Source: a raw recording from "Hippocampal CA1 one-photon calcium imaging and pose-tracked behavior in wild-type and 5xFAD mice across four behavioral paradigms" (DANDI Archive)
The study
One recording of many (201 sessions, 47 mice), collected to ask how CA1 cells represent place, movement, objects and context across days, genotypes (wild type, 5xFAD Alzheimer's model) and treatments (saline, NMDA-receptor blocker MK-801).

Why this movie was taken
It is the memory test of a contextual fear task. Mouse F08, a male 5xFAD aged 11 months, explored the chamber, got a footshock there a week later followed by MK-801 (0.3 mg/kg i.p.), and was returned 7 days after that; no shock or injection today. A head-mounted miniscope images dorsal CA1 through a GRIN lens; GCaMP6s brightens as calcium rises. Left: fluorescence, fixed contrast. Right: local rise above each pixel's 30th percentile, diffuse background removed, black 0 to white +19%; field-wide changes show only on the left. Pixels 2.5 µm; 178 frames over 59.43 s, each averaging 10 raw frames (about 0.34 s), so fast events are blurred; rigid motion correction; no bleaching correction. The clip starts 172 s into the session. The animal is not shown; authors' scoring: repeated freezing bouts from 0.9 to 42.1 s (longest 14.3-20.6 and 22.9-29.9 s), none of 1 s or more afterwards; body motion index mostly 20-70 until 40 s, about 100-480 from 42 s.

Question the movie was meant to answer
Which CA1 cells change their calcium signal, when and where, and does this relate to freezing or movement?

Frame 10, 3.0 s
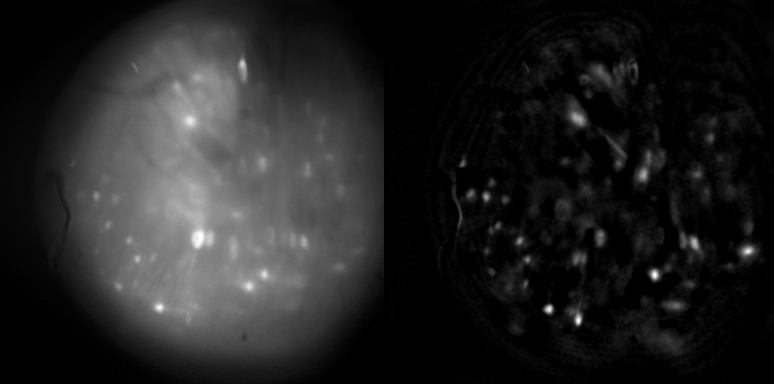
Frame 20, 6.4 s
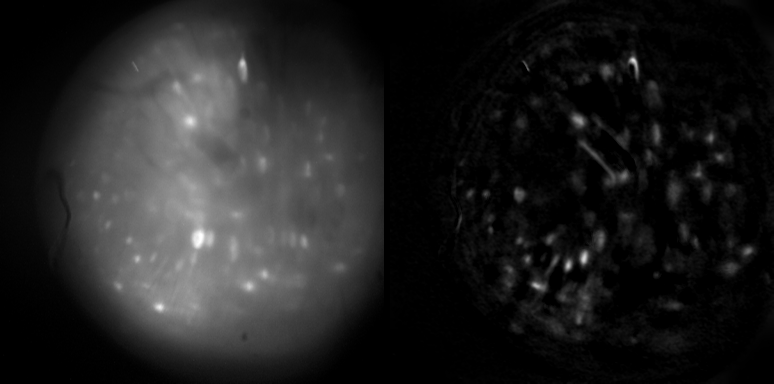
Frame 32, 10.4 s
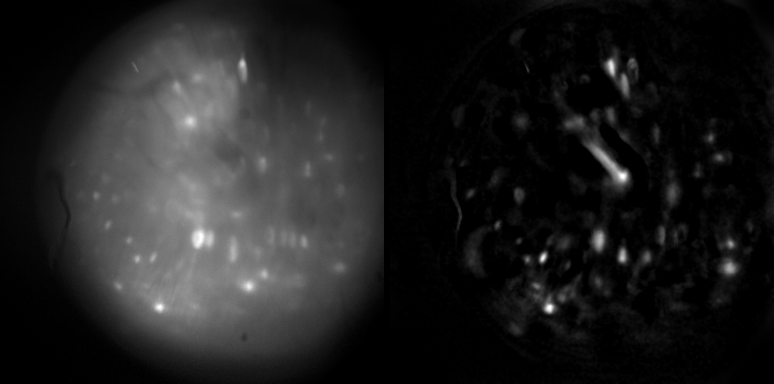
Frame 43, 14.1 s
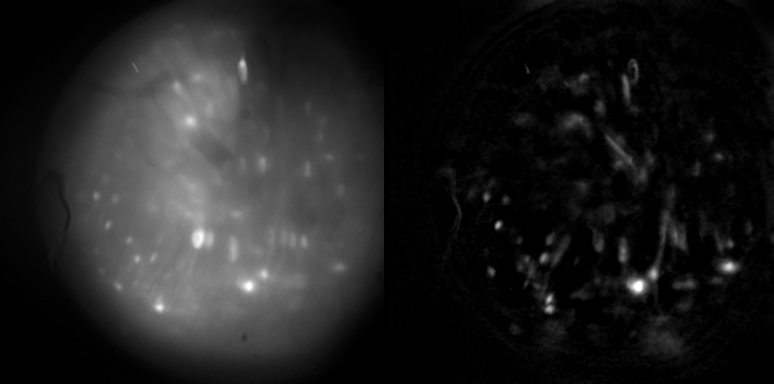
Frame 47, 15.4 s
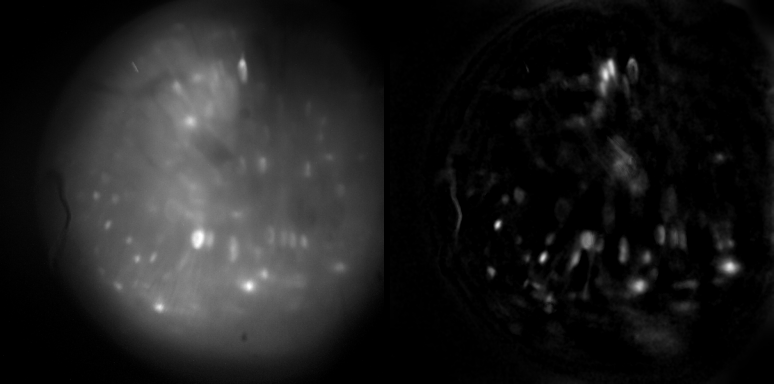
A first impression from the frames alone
The cluster that dominates during movement was already faintly visible, in the same arrangement, at 6-12 s. Seen: at 6.4, 6.7, 8.4, 10.1 and 11.8 s, faint signals sit at the sites of several later cluster cells. They include the later strongest elongated cell, the broader cell below it and two or three small cells farther right. The 8.4 s frame falls inside a scored freeze (7.6-9.3 s). Most of these signals are weak or absent through about 13-41 s and return strongly from 48 s. The notes treat the cluster as prominent only in movement. Inference: the same set is seen twice, so movement is not required for it. Either an ensemble was partly recruited early and again later, or slow focal tilt or background drift favours this region in both epochs. Graded co-appearance of nearly all its cells leans toward the optical reading. In either case the cluster is weaker evidence for movement coding.

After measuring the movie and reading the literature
Half the "movement" cells glowed earlier during freezing
Seven of twelve cells that brightened in one part of a mouse's memory centre when it finally moved had already brightened, mostly more weakly, about half a minute earlier while it was mostly frozen; the cause is not known.

When this mouse stopped freezing at about 42 s, cells in the upper right of the CA1 field became prominent. The first reader saw the same sites glowing faintly at 6-12 s. This is real, with limits. Seven of twelve late-active cells there were brighter in the freeze at 7.6-9.3 s than in any comparison block from 18-41 s; the other five were not, so 'nearly all' is too strong. The pattern match with the later map peaks at 6-9 s (partial r about 0.6) and is gone by 16 s. Spots coincide at zero offset, and blank neighbours stay flat. The rise began before 5 s, earlier than reported.

It is also not specific to the cluster: 4 of 11 other upper-right cells and 13 of 23 late-active lower cells rose in the same freeze. What returned is part of a field-wide pattern, and within the upper right the early and late changes correlate only at trend level.

The first reader favoured an optical cause. The available tests go against it. Integrated light rose in 6 of 6 of the strongest cells, by 1.13 to 2.49-fold, whereas pure defocus should roughly conserve it; none stepped at three sudden optical jumps that did disturb many other sites. Early-to-late ratios are unequal. No activity-independent reference exists inside the cluster and no demixed traces were available, so local tilt is unlikely rather than excluded.

A slow field-wide influence remains the main rival. Field brightness is high in both epochs and follows motion, and it co-varies slowly with these cells (0.58). Removing it leaves an early excess of 5.7 against at most 3.1 in later blocks. The 5-8 s decay is long for a single GCaMP6s transient.

Could the processing have made it? Averaging ten raw frames (0.34 s) cannot create a signal lasting many seconds, although it hides fast events. The percentile baseline affects only the right panel, and the signal is in the left. One-photon imaging projects depth, so out-of-focus light may contribute. The excerpt starts 172 s into the session, so earlier movement is unseen.

Seen: repeated brightening at the same cells with the motion index at 23-39 instead of 229-479. Untested: cause, place, arousal. Thus vigorous movement is not required for 7 of 12 cells; this does not show they ignore movement. No other movie gave a clean repeat (0 of 5); the same mouse's six cells co-varied modestly in another arena, unrelated to speed. CA1 activity shared by movement and immobility is known (PMC13400744); only this instance is new.

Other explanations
1. Slow field-wide state or background (neuropil, haemodynamics, out-of-focus light, arousal) modulating cell signals: about 24%. For: recurrence in several regions; global brightness tracks motion in most movies (rho 0.47-0.81 in five of six; 0.31, p=0.096, in F31). Against: contrast is normalised to local brightness; lower-field cells go both ways in the freeze (16 above, 15 below, of 57); blank sites flat; fast brightness correlates negatively (-0.48) with the six.
2. Focal or tilt shift, the first reader's preference: about 12%. For: graded slow course; edge line displaced about 0.5 px near 5.5 s. Against: integrated light rises in 6 of 6; 0 of 6 respond to three optical jumps; unequal amplitudes and peak times. Local tilt with changing out-of-focus light is not fully excluded.
3. Right-panel baseline or display artefact: about 4%. Against: seen in the left panel with a separate baseline.
4. Movement-evoked onset (before the clip or in the 4.4-5.6 s gap) outlasting the movement: cannot be excluded for onset; compatible with the best explanation, so given no separate share.

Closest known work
Nearest opened: PMC13400744 (passages). Head-fixed mouse CA1: place cells keep coding location in awake immobility and a subset raises firing with small facial-movement arousal events. Same: cells active in movement remain active in stillness, graded by state. Differs: electrophysiology, head-fixed, no fear test. Left as new: only this one instance, in a freely moving 5xFAD mouse during fear-test freezing.
PMC6608968 (passages): CA1 ensemble in freely moving trace fear conditioning, repeatedly active and correlated with freezing. Differs: tone-locked cells, not cells of a later movement period.
PMC12405281 (passages): one-photon CA1 imaging in 5xFAD fear conditioning. Same method and model. Differs: in the passages read, activity parameters and their correlation with freezing episodes, not recurrence of a cell set.
PMC12517686 (abstract only): synchronous CA1 ensembles in immobility and locomotion. Differs: millisecond voltage imaging, novelty.
PMC7359370 (abstract only): correlated ventral CA1 ensembles at fear retrieval. Differs: ventral, shock-related.
PMC7318612 (abstract only): z-motion artefact correction; method relevant to rival 2.

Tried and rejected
- Plain correlation of early and late difference maps (0.64 upper right): shared baseline inflates it to about 0.5 by itself; replaced by partial correlation.
- Cells selected from the late map: replaced by whole-clip selection.
- 13/13 blocks for six cells chosen on overlapping frames: circular; replaced by all 12 late-active cells (7 of 12) and a split-window test (6 of 7).
- Cluster-specific ensemble: not supported (4 of 11 other upper-right and 13 of 23 lower late-active cells also rise).
- Second-moment widths: insensitive to amplitude; supplemented with Gaussian fits and integrated light.
- Frame-difference correlations (0.04-0.08): too noisy.
- Cross-movie map similarity: confounded by closeness in time.
- Region contrast and phase correlation: mixed with activity, not pure focus measures.
- A check failed on a syntax error and produced nothing.

